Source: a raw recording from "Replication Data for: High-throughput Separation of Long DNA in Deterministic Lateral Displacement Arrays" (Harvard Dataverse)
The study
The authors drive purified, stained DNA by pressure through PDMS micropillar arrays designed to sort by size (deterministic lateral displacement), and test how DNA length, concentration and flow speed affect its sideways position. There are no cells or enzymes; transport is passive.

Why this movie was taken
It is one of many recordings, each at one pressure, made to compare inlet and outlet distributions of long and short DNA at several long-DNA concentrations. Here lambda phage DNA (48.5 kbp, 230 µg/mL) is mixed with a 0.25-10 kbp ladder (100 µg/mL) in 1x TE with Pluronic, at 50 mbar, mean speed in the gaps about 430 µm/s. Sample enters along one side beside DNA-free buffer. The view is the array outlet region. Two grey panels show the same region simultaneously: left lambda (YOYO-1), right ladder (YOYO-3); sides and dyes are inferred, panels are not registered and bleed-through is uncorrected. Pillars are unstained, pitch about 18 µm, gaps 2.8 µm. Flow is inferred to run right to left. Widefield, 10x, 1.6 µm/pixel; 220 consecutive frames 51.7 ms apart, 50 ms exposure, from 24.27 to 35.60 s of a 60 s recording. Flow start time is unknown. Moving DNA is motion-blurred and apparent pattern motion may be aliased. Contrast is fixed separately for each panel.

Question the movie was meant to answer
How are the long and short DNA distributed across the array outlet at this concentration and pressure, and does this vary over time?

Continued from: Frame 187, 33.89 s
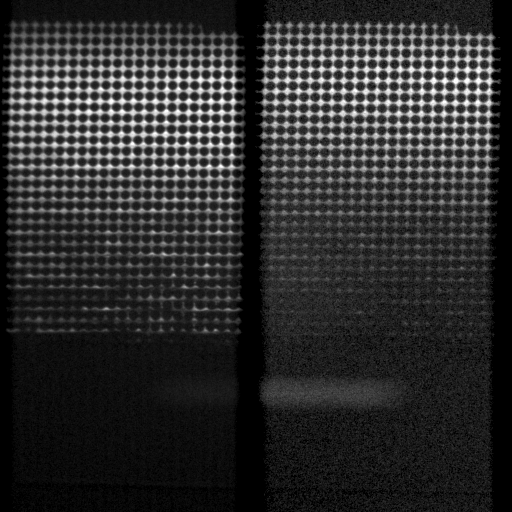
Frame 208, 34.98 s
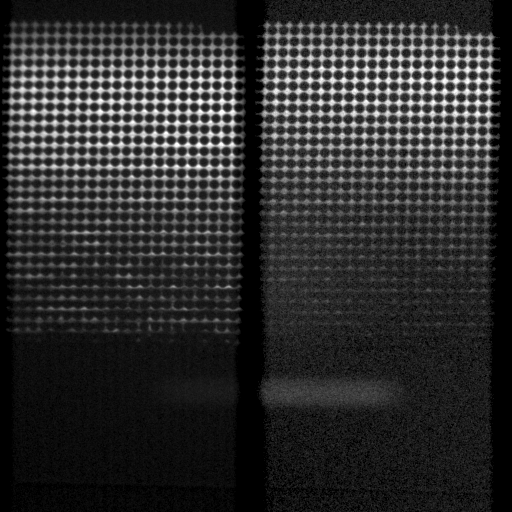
Lambda DNA's latest cross-lane load travels through most of the outlet and loses its sharp contrast with the dim stretch ahead, probably because its lanes and individual objects move at unequal speeds. A bright segment in the third lane covers six to seven pillar spacings in 0.52 s (about 230 µm/s), and one eight lanes in covers about six (near 210 µm/s), both without changing lane.

In the outermost lane, a compact head starts slowly, at roughly 140 µm/s, then opens into a U and a longer, fainter strand as it speeds up to about 185 µm/s. Earlier DNA in this lane gained speed over the same stretch, so the lane's flow accounts for most of this; release from brief pillar contact is possible but not needed, and blur contributes to the shape.

Between the third and fourth lanes, one sideways gap stays lit for most of a second, until about 34.7 s, while both lanes flow past; its flickering brightness allows successive captures as well as one held molecule. A few other bridges and faint spots beyond the last filled lane persist or recur. The overall gradients remain steady, but the sixth lane keeps draining and the fluctuations are not confined to lambda's sparse edge.

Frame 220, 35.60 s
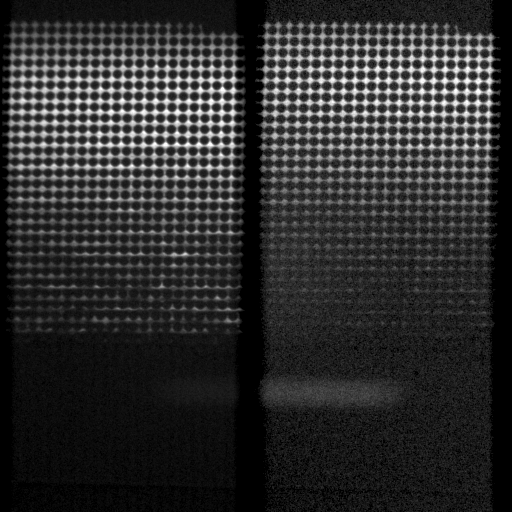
Lambda DNA ends the movie as it began, with intermittent traffic on its far side over a steady overall distribution. A compact head in the fifth lane from the outer edge lags, covering five to six pillar spacings in 0.62 s (about 165 µm/s) and ending with a short arm in the sideways gap. Segments nine and ten lanes in run near 260 µm/s until they approach the outlet's downstream edge. Loose DNA accelerates by about a quarter along the view, from about 200 to 255 µm/s, so part of this difference is position; the head, still upstream, is only modestly retarded. A long third-lane file averages about 200 µm/s without changing lane, and new DNA enters the second and third lanes upstream. The faint spots beyond the last filled lane largely disappear.

Across these 11.3 s, lambda's centre stays about two rows beyond the ladder's and shifts by under a third of a row, so separation is steady but partial. Individual lanes change much more, in the well-filled half as well as at the edge: the eleventh lane has fallen by about a third from its peak at 25.4 s, and the ladder panel follows it proportionally. Strands in the outer lanes leave a nearly fixed faint copy in the ladder panel, as bleed-through would, but the ladder's share of the fluctuations doubles in the middle lanes, so there ladder DNA probably does travel with lambda. Entanglement and uneven supply both remain possible causes.

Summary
Pressure-driven flow carries purified DNA passively through the pillar array. In deterministic lateral displacement, small coils follow the streamlines, while coils above a critical size are bumped sideways along the array tilt. Lambda DNA is soft and, at 230 µg/mL, overlaps roughly twofold in the feed (scaled from PMC10893274), so shear and entanglement could alter its effective size.

From 24.27 to 35.60 s, the ladder peaked about six rows from the sample-side edge and thinned gradually. Lambda peaked about two rows further in and reached the last lanes before the array's far boundary. This overall pattern held, but single lanes did not: the fifth from the outer edge lost about 40% of its load (28.1–30.1 s), the sixth swelled and drained (31–35.6 s), and the eleventh fell by a third from its 25.4 s peak. Loose DNA sped up along the view from about 200 to 255 µm/s, and in the outermost lane from about 120 to 245 µm/s. No sustained lane changes were seen, but with a 1/50 row shift the view is too short to tell bumping from zigzag motion. A compact clump entered around 26.1 s, travelled at about 140–195 µm/s and left intact at about 28.25 s.

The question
The movie answers it partly. At this concentration and pressure, lambda's centre lies about two rows (roughly 36 µm) beyond the ladder's and the distributions overlap broadly, so separation is partial. Over 11.3 s lambda's centre shifts by under 0.3 row and its summed signal by under 1%, so the mean is steady. Lane loads vary strongly, with standard deviations of about 8–15% in lanes 1–6 and up to 14% further in, and the ladder panel follows lambda. Bleed-through explains much of that in the outermost lanes, but the ladder's response doubles in the middle lanes, so some co-transport is likely. In the companion 10 mbar recording, lambda is much dimmer in the first rows at the sample edge and most middle-lane loads fluctuate several-fold less, though slower flow also samples fewer changes. Uncorrected bleed-through, separate contrasts and a single outlet view leave true shares, inlet profiles and slower drift unresolved.

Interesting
Lanes in the well-filled half change load by 10–30% over seconds, some neighbours in opposite directions, while the total stays constant (25–34 s). DNA may be redistributed between lanes upstream, by elastic flow instability or uneven supply. I am confident of the changes, not the cause. In the outer lanes, the apparent cross-lane loads (26.5, 30.7, 33.9 s) are only weakly supported: neighbouring lanes correlate at about 0.06–0.08. Lane intensities at inlet and outlet across concentrations, with tracer beads, would test this.

Slow objects mostly speed up downstream, as all DNA does, so position explains much of their apparent delay and recovery. The clump (slowest near 27.2 s) and the near-halt at about 32.5 s still exceed this, and brief contact with pillars or the boundary is likely. Bead velocimetry, higher magnification and varied surface coating would help.

DNA persists in some sideways gaps for 0.2–1 s while its lanes flow past, mostly upstream, and gaps beside the sixth lane fill one after another as its load passes (31.9–33.8 s). It may be draped around pillars or trapped in slow fluid; I am fairly sure retention is real, though a focus difference could exaggerate its upstream bias. Sparsely labelled lambda beside tracer beads would distinguish these.

